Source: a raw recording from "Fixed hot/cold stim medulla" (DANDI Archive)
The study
The authors image live larval zebrafish while the water flowing past them is warmed and cooled, to ask how neurons of the medulla represent hot and cold. Optical planes through the hindbrain were recorded one after another, each during its own run of the same temperature sequence.

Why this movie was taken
It is one plane (index 17) of many, from fish 71, 6 days old, nac -/-; Elavl3-H2B:GCaMP6s; it was not chosen for what it shows. The nuclear calcium indicator makes each small spot a nucleus, brighter when its neuron is active. Single grey panel, 448 px wide, 0.893 µm pixels; the field may include neighbouring regions. 171 frames, each a 6.3 s average, 0-1068 s, so fast events are blurred. Smoothed, fixed contrast, no motion or bleaching correction; focus may drift, speckle is photon noise, and orientation may be rotated or mirrored. Approximate temperatures: 24.5 °C to 42 s; cooling to 21.1 by 92 s; warming in steps to 23.6 (119 s), 27.4 (177 s) and 30.4 (237 s), held to 321 s; cooling to 20.9 by 436 s, 19.5 by 513 s; warming to 23.3 (556 s), 24.7 (638 s), 29.5 (688 s); cooling from 749 s to 25.9 (825 s), 24.6 (883 s), 20.5 (936 s); warming to 25.3 over 994-1021 s, then near 25.6.

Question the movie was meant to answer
Does fluorescence of nuclei in this plane change with water temperature, and if so where and when?

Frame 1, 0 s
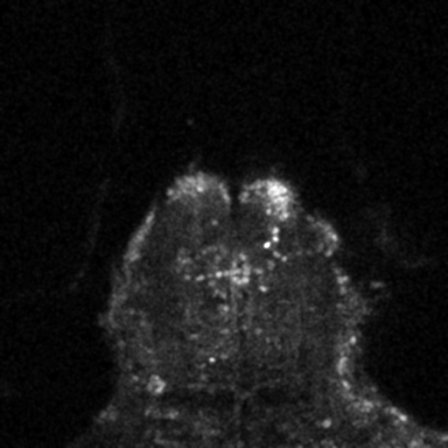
The larval hindbrain turns skin temperature into behaviour. In earlier zebrafish work, trigeminal and other somatosensory neurons carry thermal signals into the medulla, where some neurons follow absolute temperature, others its rate of change, and these signals feed premotor circuits that adjust swimming. Here most neurons carry GCaMP6s on histone H2B, so a nucleus brightens when firing raises its calcium. Nuclear calcium rises and clears over seconds, so the reporter suits sustained or slow responses rather than single spikes. Warming and cooling the flow will test which cells prefer hot, cold or change.

At 24.5 °C, before any change, the tissue is at its baseline. Nuclei crowd along the margins and in two paired lobes separated by a midline cleft, around dimmer tissue that is probably mostly neuropil, where axons and dendrites meet and nuclei are few. Other planes of this fish taper into the spinal cord on the lobes' side and open into the fourth ventricle and cerebellum at the other end, so the lobes mark the caudal end of the section. A compact group sits near the midline with a row of nuclei running sideways from it, and a short chain of very bright nuclei lies just rostral to the brighter lobe. That lobe outshines its partner, which could mean higher tonic activity, but uneven expression or a tilted plane would look the same. I cannot name the nuclei in the lobes from this plane alone. Only changes over time can show which bright cells are temperature-driven.

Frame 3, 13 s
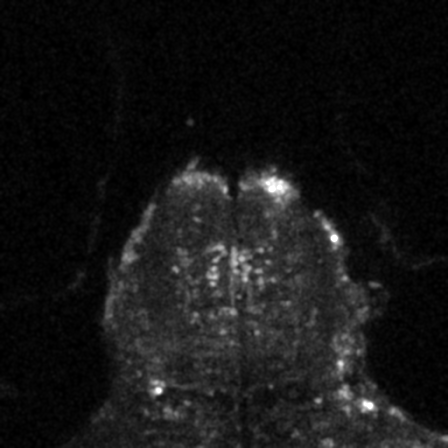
The tissue is still at 24.5 °C, so nothing here can be a temperature response, and most of the change is probably a different depth of brain coming into focus. The very bright chain rostral to the brighter lobe fades by 6 s and is almost gone by 13 s, while the sideways row near the midline gives way to nuclei in short lengthwise groups on both sides of it. Calcium changes can dim or brighten a nucleus but cannot rearrange nuclei, and the lobes and margins change texture at the same time. A small drift in depth or a stage still settling would do this.

The lengthwise grouping fits earlier work showing larval hindbrain neurons arranged in columns by cell type. One nucleus at the lateral margin is very bright at both 6 and 13 s; it could be active or newly in focus. The first frame is therefore a poor baseline, and the chain should not be tracked as a candidate thermal responder.

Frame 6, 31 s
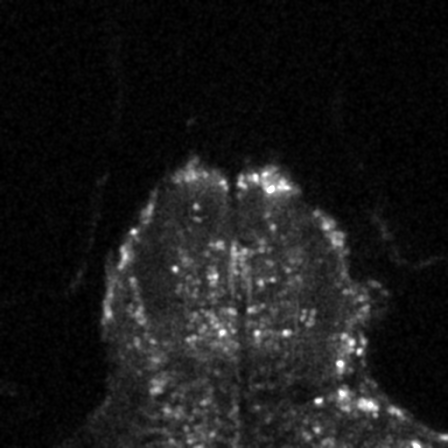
The hindbrain is still at constant 24.5 °C, so these changes are not a thermal response. Through 19–25 s the section probably finishes settling: a few nuclei appear in the field beside the midline that lies rostral to the columns, and the lobes, earlier a blur, resolve into separate nuclei. At 31 s that whole field brightens in one step, together with cells farther rostral, the string along the lateral edge of the neuropil on the dim-lobe side and both margins. The columns, lobes and margins meanwhile keep their nuclei in place. Neurons with little nuclear calcium are nearly invisible with this reporter, so a shared burst of firing could make whole rows appear. This fits better than refocusing, although a slight tilt may add to it.

Two nuclei facing each other across the midline are clear by 19 s and stay bright, joined at 31 s by a third farther lateral. The lateral-column nucleus on the dim-lobe side also brightens at 31 s. Mirrored partners firing together suggest a bilateral drive such as a swim command, but no tail movement is recorded. The bright lateral-margin nucleus has dimmed while its neighbours appear, so it is not simply steadily active. Cooling is still about 11 s away.

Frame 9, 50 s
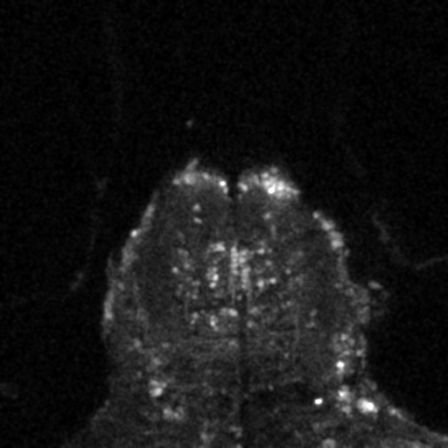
The shared burst ends before cooling starts, and the first moments of cooling produce no clear response. By 38 s, still at 24.5 °C, the field rostral to the columns has lost most of its extra signal, along with the string at the lateral edge of the neuropil. The mirrored nuclei, their lateral partner and the lateral-column nucleus fall in the same step. The columns, lobes and margins keep the same layout, so calcium clearing after common firing explains this better than a change of depth. Faint strands running across the tissue show once the nuclei dim; these are probably commissural axons or neuropil linking the two sides.

The mirrored pair rising and falling together favours a shared input over chance firing in each cell. Such a burst at constant temperature also means that later bursts cannot be credited to cooling on timing alone.

From 38 to 50 s the same nuclei persist, including the paired columns at the midline, so the section is steadier. With cooling only about 8 s old and probably under 1 °C, slow nuclear calcium may not yet report a cold response.

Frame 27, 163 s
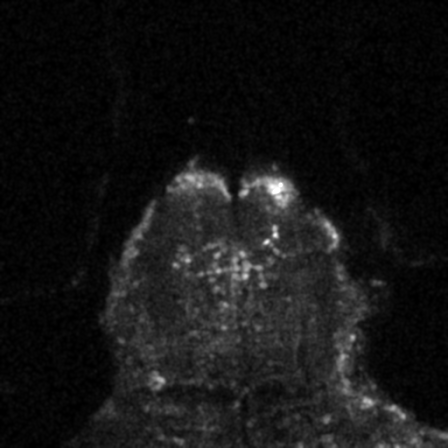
Cooling brings repeated activity, starting with a second shared burst. At 63 s, near 23 °C, nuclei in the field rostral to the columns, farther rostral and along both margins brighten together and largely fall back by 69 s, with the columns and lobes in place. The nucleus in the lateral column on the dim-lobe side is modest at 57 s, very bright at 63–69 s, dips at 75 s, is very bright again at 82–94 s as the water reaches 21 °C, and is back near its earlier level by 107 s, after warming begins. Its neighbours keep their pattern, so firing is more likely than refocusing. The cell also rose with the burst at 31 s, before cooling, so falling temperature may prolong or favour its firing rather than be required for it. The nucleus on the opposite lateral margin also brightens during cooling, but stays bright through 157 s, so it does not simply follow cold.

The depth of the section then changes. The compact midline group and the bright chain rostral to the brighter lobe appear briefly at 132 s, give way to columns again by 144 s, and return from 157 to 163 s, much as at 0 s. Their reappearance during warming is therefore not evidence of heat responses.

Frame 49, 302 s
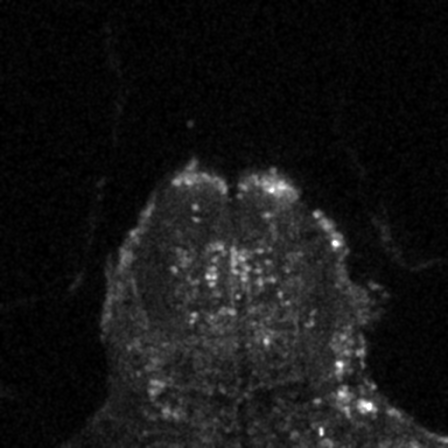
Warming gives one brief marginal signal and the first sustained heat candidates, in a plane that stays steady from 163 to 276 s. A nucleus in the lateral margin on the brighter-lobe side is already very bright at 188 s, stays so to 239 s as the water climbs to 30.4 °C, then falls back by 258 s while the heat is held. Its neighbours barely change, so calcium probably rose from firing; but the same site was also bright at 6–25 s and from 69 to 157 s, so warming is not its only trigger.

A second nucleus, farther rostral and just off the midline on that side, flickers on as the hold temperature is reached, stands out from 258 s and persists through 302 s. It was dark at 24.5 °C and during cooling, as a slow or sustained heat response would be. A third, far rostral and lateral, climbs from about 239 s to 302 s. Most other nuclei hold their brightness through the warming.

From 283 s, and clearly by 302 s, the chain and sideways row vanish and lengthwise columns reappear at constant temperature, so the depth has shifted again. The off-midline nucleus stays visible at its site across that change, which argues that its brightness is not produced by focus. The bright marginal nucleus now seen lies about 5 µm from the earlier one and is probably a neighbour.

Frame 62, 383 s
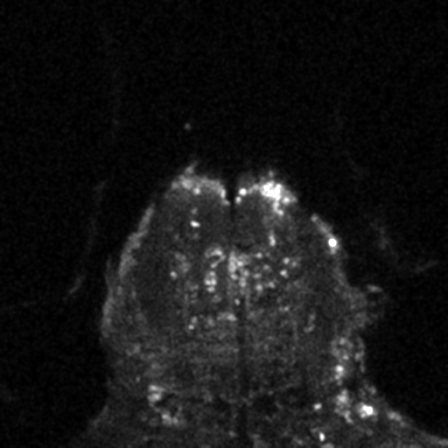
Cooling from the heat hold ends the best heat response so far. The off-midline nucleus rostral to the columns stays bright through 371 s, strongest at about 333–339 s when neighbours join it briefly, then drops to background by 377 s, when the water is near 26 °C. The columns and the surrounding field keep their layout across that drop, so falling calcium is the better explanation: the neuron was on in the heat and early cooling, and switched off well after cooling began. The far-rostral lateral nucleus dips and brightens again by 377–383 s, so it does not follow temperature in the same way.

In the lateral margin on the brighter-lobe side, one nucleus flickers until about 320 s, while a neighbour about 5 µm away climbs from 339 s and is intense by 364 s. Falling temperature could be driving it, but it has already been bright at constant temperature and during warming, so spontaneous firing is equally possible. Nuclei in the brighter lobe also intensify by 371 s, which may be activity rising with cooling.

The depth drifts slowly meanwhile. By 383 s the lobe shows new nuclei down its inner edge, so its still stronger signal is probably partly refocusing. The later, colder phase will be a better test.

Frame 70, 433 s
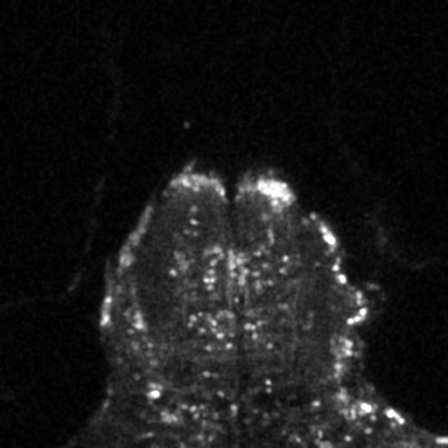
Late in the cooling, one nucleus in the lateral column on the dim-lobe side gives the clearest single-cell signal. It is modest through 402 s, very bright at 408 and 415 s, and nearly back to its earlier level by 433 s, while its neighbours barely change. It lies where the candidate of the first cooling lay and is probably the same cell. A repeat strengthens a cooling link, but its decline before the water stops cooling argues against a simple readout of cold.

Nuclei rostral to the columns, on both sides of the midline, emerge faintly at 402 s, clearly at 408 s in step with the lateral neuron, and persist, while the columns keep their layout. Cold-driven or swim-related premotor firing could do this, and the shared timing favours it. The brighter lobe's inner-edge nuclei are being lost, however, so a slight tilt may contribute.

Marginal nuclei brighten last, on both sides by 427–433 s. This could be late recruitment by cold, or refocusing.

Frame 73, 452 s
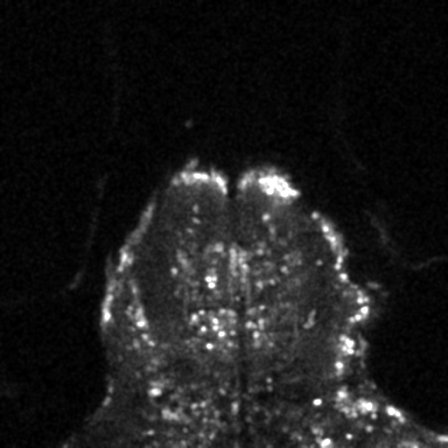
The hindbrain near 21 °C is active in repeated shared bursts. The nucleus in the lateral column on the dim-lobe side, at the position that flared at 408–415 s, is modest at 433 s, very bright at 440 and 446 s, and back down by 452 s, while the columns around it hold their layout. Cold may make such bursts likelier, but the water is only creeping below 21 °C, so the cell is not simply reporting temperature; spontaneous or swim-related bursts remain possible.

The midline field rostral to the columns brightens at 440 s, dims at 446 s and is strongest at 452 s, on both sides. Two mirrored nuclei at its rostral edge, the positions that lit at 19–31 s, flash in the same rhythm. Nuclei in the field, columns and margins stay at their sites through these steps, so common firing explains the rhythm better than a depth shift. The lateral neuron joins at 440 but not at 452 s, so the bursts do not recruit the same cells each time. The lobes do change texture at 452 s, so some local refocusing there is possible. A marginal nucleus on the brighter-lobe side fades over the interval, arguing against general recruitment of the margin by cold.

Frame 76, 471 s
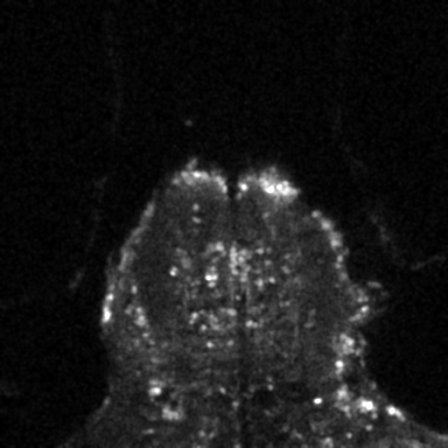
Cooling is now very slow, around 20–21 °C, yet many nuclei lose signal, so cold is not holding them at their peak. The midline field rostral to the columns, which peaked at 452 s, weakens by 459 s, drops sharply on both sides by 465 s and stays lower. The mirrored nuclei at its rostral edge fall with it, as do nuclei farther rostral, the margin on the brighter-lobe side and that lobe. The columns and margins keep their nuclei in place, so calcium clearing after a shared burst is the simplest reading, although a small tilt cannot be excluded. Faint crosswise strands, probably fibres, show more clearly once the nuclei dim. The field and margins remain brighter than at 38–57 s, so some activity may persist in the cold.

One nucleus at the brighter lobe's medial rim turns bright at 465 s and stays so, either firing or newly in focus. The lateral column on the dim-lobe side shows a third, weaker rise at 471 s, about half a minute after the second; the water remains cold, so its episodes come and go rather than track temperature.

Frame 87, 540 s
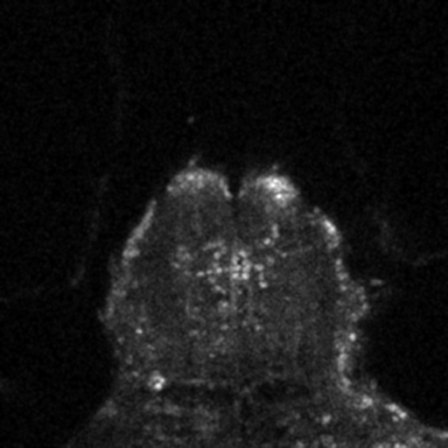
Two mirrored nuclei rostral to the midline columns flicker together through the coldest part of the run. They are bright at 478 s, weak at 490 s, bright at 503 s as the water nears 19.5 °C, dim at 509 s, and bright from 515 s to 534 s, early in warming. Both sides rise and fall in the same frames while most of the columns hold steady, so a shared input explains this better than depth. They occupy the same positions as the pair that flashed at 19–31 s and 440–452 s. Because they also fired at constant 24.5 °C, and keep firing as warming starts, they do not report cold itself; bilateral premotor bursts, perhaps commoner in the cold, fit better. Two nuclei just rostral to the field fade between 484 and 503 s, and a crosswise strand, probably a fibre, shows beside the pair, so a slight depth change may add to the picture.

By 540 s the rostral field and the mirrored pair are gone, and the compact midline group, its sideways row and part of the bright chain are back, much as at 0 and 163 s. This is an abrupt depth shift. It came during warming, as at 163 s, so a thermal or movement-related displacement is possible, but the pair cannot be followed further.

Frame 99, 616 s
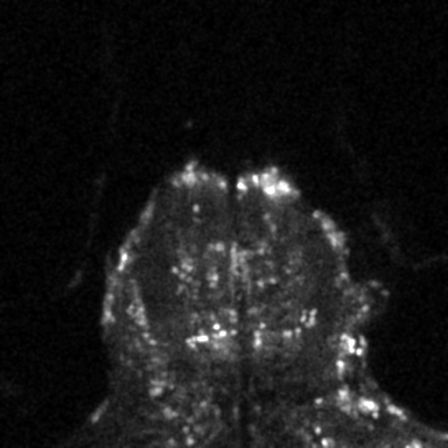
Warming coincides with renewed activity in the lateral margin on the brighter-lobe side. One nucleus there is modest at 540 s, bright by 553 s, intense by 559 s as the fast rewarming from 19.5 °C levels off near 23 °C, and still so at 609 s. The midline group, its sideways row and the chain keep their layout through 603 s, so calcium rising in a firing neuron explains this better than refocusing. It lies at the site that was intense at 188–239 s. The same site was also bright at 6–25 s, through the first cooling and during cooling at 364–446 s, so neither heat nor warming alone explains it; long plateaus of firing loosely related to temperature fit better. A nucleus beside the cleft and one in the chain brighten more briefly; most others hold steady.

By 609 s the section has shifted again, with temperature changing slowly, and columns replace the midline group and chain. A bilateral crosswise band farther rostral then lights strongly at 616 s, together with the mirrored nuclei beside it and both margins, while the columns largely stay put. A shared burst at nearly constant temperature probably adds to the new focus, so it is not a warming response.

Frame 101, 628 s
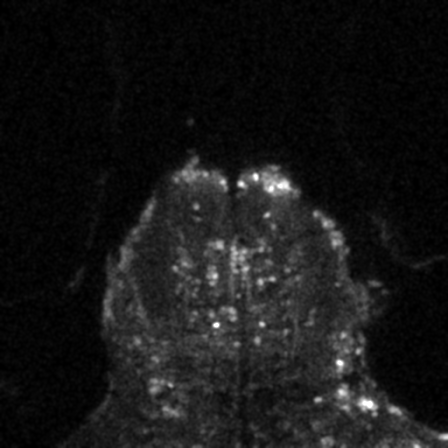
The hindbrain shows no clear response to the nearly steady water, close to 24.7 °C; the burst seen at 616 s dies away. The bilateral crosswise band weakens by 622 s and is nearly gone by 628 s, when faint lengthwise strands, probably axons, show where some of its nuclei were. The lateral string on the dim-lobe side thins to a strand and the marginal cluster beside the band dims. The columns, lobes and margins keep their layout, so calcium clearing over about ten seconds explains most of this, with a small residual depth drift possible in the rostral tissue.

Two mirrored nuclei just caudal to the band stay bright throughout. They sit about 5 µm from the pair that flickered at 478–534 s, which here fades with the band, so they are probably different cells with tonic activity or strong expression. One nucleus in the band stands out at 622 s and fades by 628 s, a brief calcium event or passage through focus.

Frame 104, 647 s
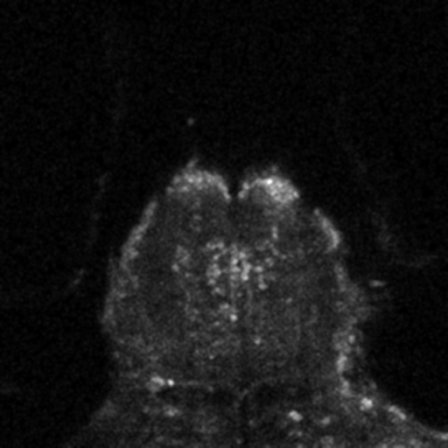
The hindbrain shows no clear heat response as the second major warming begins; an abrupt depth shift dominates, and it arrives within about 10 s of warming onset. Through 641 s the midline columns and margins keep their layout. By 647 s the midline nuclei are regrouping into the compact arrangement seen at 163–276 and 540–603 s, the marginal nuclei blur into a smooth edge, and two arched strands, probably fibres or a tissue boundary, meet at the rostral midline. Firing cannot rearrange tissue this way. The same section has now returned during each warming phase, near 157, 540 and 647 s, which suggests that the water change or a heat-provoked movement displaces the brain, although similar shifts also came at constant temperature.

Before that step, signal falls selectively. Two nuclei on the medial side of the brighter lobe dim by 635 s, and of the mirrored pair still bright at 628 s, the partner on that side fades by 641 s while the other stays bright until the shift. Calcium may be clearing after spontaneous firing, or the section may be tilting slightly. This uneven fading gives no support to a shared drive to that pair, whose response to warming can no longer be followed.

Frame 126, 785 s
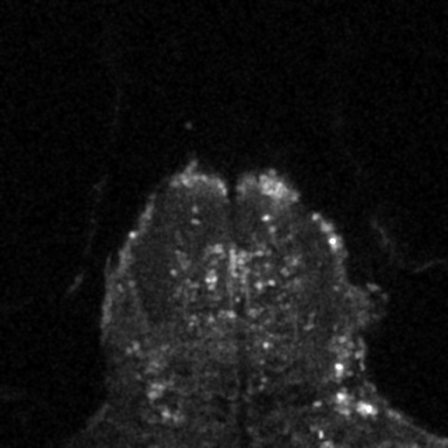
The second warm period brings two signals. One neuron in the lateral margin on the brighter-lobe side is undistinguished at 647 s, intense by 653 s, about 15 s after warming starts and still near 25–26 °C, and stays intense to 748 s. The midline nuclei keep their layout and brighten little, so sustained firing explains it better than refocusing. Its site was also intense at 188–239 and 553–609 s, but equally during cooling at 69–94 and 364–446 s, so warming is at most one trigger.

The better heat signal comes late. The nucleus just off the midline, rostral to the columns, the one bright from 258 to 371 s in the first heat hold, is dark through 729 s, appears at 735 s and is bright at 754–785 s, near 30 °C and into early cooling. A far-rostral lateral nucleus that climbed in the first hold does so again, from about 710 s. Repeats at the same sites in two heat periods favour slow heat responses over chance, although the delay differs.

By 760 s, soon after cooling begins, the arched strands vanish and midline nuclei regroup: another depth shift. The off-midline nucleus is bright just before and after it, so focus does not create its signal. The marginal neuron has already begun to dim at 754 s and is bright again by 779 s.

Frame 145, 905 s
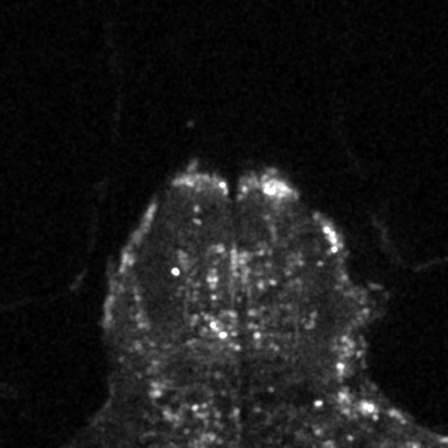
Cooling first switches off the heat candidate, then brings a shared burst. The off-midline nucleus rostral to the columns stays bright to 798 s, weakens at 804 s and is at background by 811 s, near 26.6 °C, while the surrounding layout holds. It went dark near 26 °C in the previous cooling, so a repeated heat-off point strengthens it as a heat responder. The far-rostral lateral nucleus fades later, between 836 and 861 s.

From 785 to 886 s the columns keep their layout and most nuclei hold steady, so slow cooling recruits few cells. By 898 s, about 15 s into the fast cooling, the nucleus in the dim-lobe-side lateral column rises, and at 905 s, near 23 °C, it is intense while its neighbours barely change. Nuclei in the midline field rostral to the columns, the mirrored pair, a row in the brighter-lobe-side margin and many far-rostral cells brighten in the same frame without rearranging. The cell flared in both earlier cooling phases too, which supports a cooling link, but it and the field also rose together at constant temperature at 31 s, so cooling probably makes shared premotor bursts likelier rather than acting on this cell alone.

The bright marginal nucleus stays high through 854 s, dims by 867 s, and brightens again from 892 s during cooling, so it is not heat-only.

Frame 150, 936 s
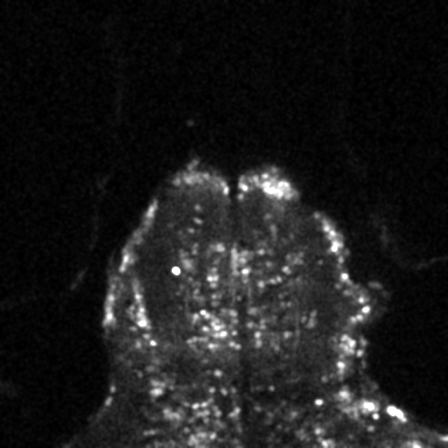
The late cooling brings a second shared burst. In the dim-lobe-side lateral column, the intense nucleus falls to a lower level by 924 s, then is very bright again at 930–936 s, while the water cools continuously to about 20.5 °C. The midline field rostral to the columns, the lateral strings, both margins and many far-rostral nuclei fade and return in nearly the same rhythm, and the mirrored pair flashes at 905 and again at 930–936 s. The columns, lobes and most marginal nuclei stay in place through this, and crosswise strands, probably fibres, are clearest simply when nuclei are dim. Bursts of common firing, perhaps tied to swimming in the cold, explain this best, with a small depth wobble possible in the rostral tissue.

The paired nuclei just medial to the lateral neuron stay bright throughout, so the burst is selective even among neighbours. By 936 s both margins and the rostral field are at their richest of the run. Signal was also high there in the earlier cold near 440–530 s and weak in the warmth, so cold probably raises the background activity on which these bursts ride. The lateral neuron's fall within continuous cooling still argues against a simple readout of falling temperature.

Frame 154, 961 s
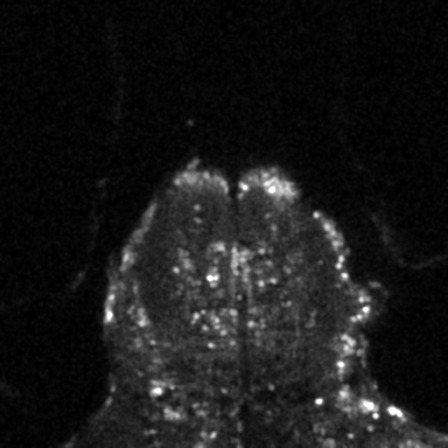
The lateral-column neuron on the dim-lobe side lets its calcium fall after a burst while the water is still cold, near 20.5 °C. Its nucleus stays very bright through 949 s, fades at 955 s and is modest by 961 s, while its neighbours hold steady and the bright paired nuclei medial to it stay strong. This suits adaptation once cooling stops, or a spontaneous burst ending, but not a readout of absolute cold.

The midline field rostral to the columns behaves differently: it drops sharply by 942 s, together with the far-rostral nuclei, then changes little. The columns, lobes and margins keep their layout, so this looks like calcium clearing after the 936 s burst, with the lateral neuron firing on for longer.

Two mirrored nuclei at the field's rostral edge brighten together at 955 s and dim by 961 s. They have flashed as a pair many times at these positions, so a brief shared input is much likelier than focus wobble.

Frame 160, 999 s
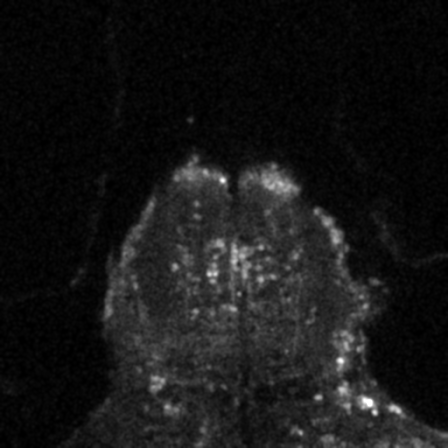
The hindbrain gives no clear response to the coming warmth. Most of its loss of signal starts while the water is still cold, so neither renewed warming nor absolute cold explains it. The midline field rostral to the columns is bright at 974 s, when nuclei farther rostral also peak briefly, weakens from 980 s and is reduced to a few nuclei by 999 s, only about 5 s after warming resumes. Far-rostral nuclei and both margins fade alongside it, and crosswise and lengthwise strands, probably fibres, become clearer. The columns keep their layout and dim slightly, and the lobes and margins keep theirs, so declining activity after the last cold burst fits at least as well as a tilt; the movie cannot separate them here.

The lateral-column neuron on the dim-lobe side stays modest, with no new burst during steady cold, again arguing against a readout of absolute cold.

The lobes may hold some independent activity. Both are brightest around 974 s, yet a nucleus beside the cleft in the brighter lobe has already faded by then, and its counterpart across the cleft stands out from 986 s while its surroundings dim. Spontaneous firing or local refocusing could produce either change.

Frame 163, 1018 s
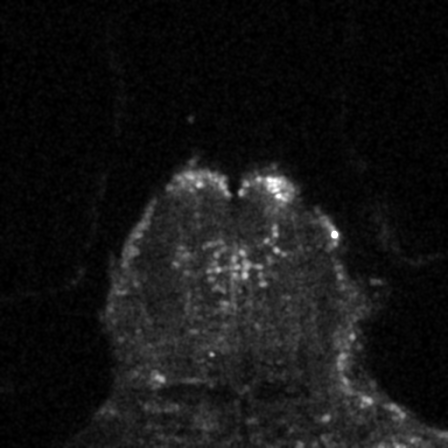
Rewarming again coincides with strong calcium in one neuron of the lateral margin on the brighter-lobe side. Its nucleus is bright at 1005 s and more intense by 1011–1018 s, as the water climbs from about 20.5 toward 25 °C. Its first appearance coincides with a depth shift that restores the compact midline group, sideways row and chain, so onset cannot be timed. The layout then holds, so the later increase more probably reflects firing.

This site was also active during the rewarmings near 188, 559 and 653 s. But it was just as bright at constant 24.5 °C early on and during cooling, at 69–94, 364–446 and 892–924 s, when the columns section was in view. Rising temperature is therefore neither necessary for its activity nor clearly its cause; long on-and-off plateaus that sometimes start with warming describe it better.

The compact section itself has now returned during every warming phase, near 157, 540, 647 and 1005 s, which makes a warming-locked displacement of the tissue or stage more plausible. Nuclei in the brighter lobe intensify by 1018 s, and one in the chain brightens, perhaps through warming-related firing or slight refocusing; most midline nuclei barely change.

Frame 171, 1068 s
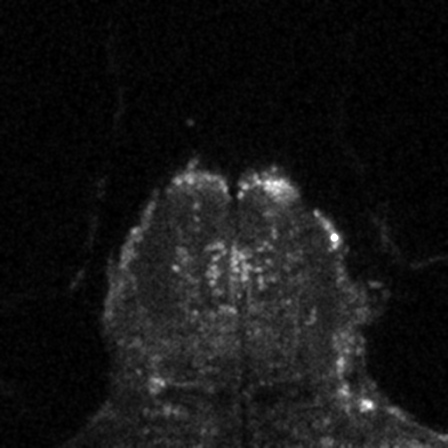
The lateral-margin neuron on the brighter-lobe side keeps high calcium after rewarming ends. Its nucleus stays intense from 1018 to 1068 s, although the water has been near 25.6 °C since about 1021 s. Nuclear calcium left over from a brief burst should have cleared by then, so continued firing is more likely; warming may have started this activity, but does not explain its persistence.

Around it the section drifts gradually. The chain rostral to the brighter lobe fades from its rostral end by 1037 s and is almost gone by 1062 s, while the sideways row gives way to lengthwise columns and nearby marginal nuclei emerge. This replacement at steady temperature again points to depth rather than shared firing.

Over the whole run, one off-midline nucleus is the best heat candidate, having been bright in both heat periods and dark at this temperature. The lateral-column neuron and a bilateral population fire in shared bursts, mostly but not only during cooling. The marginal neuron turns on and off at every temperature. Most other nuclei show no consistent temperature response.

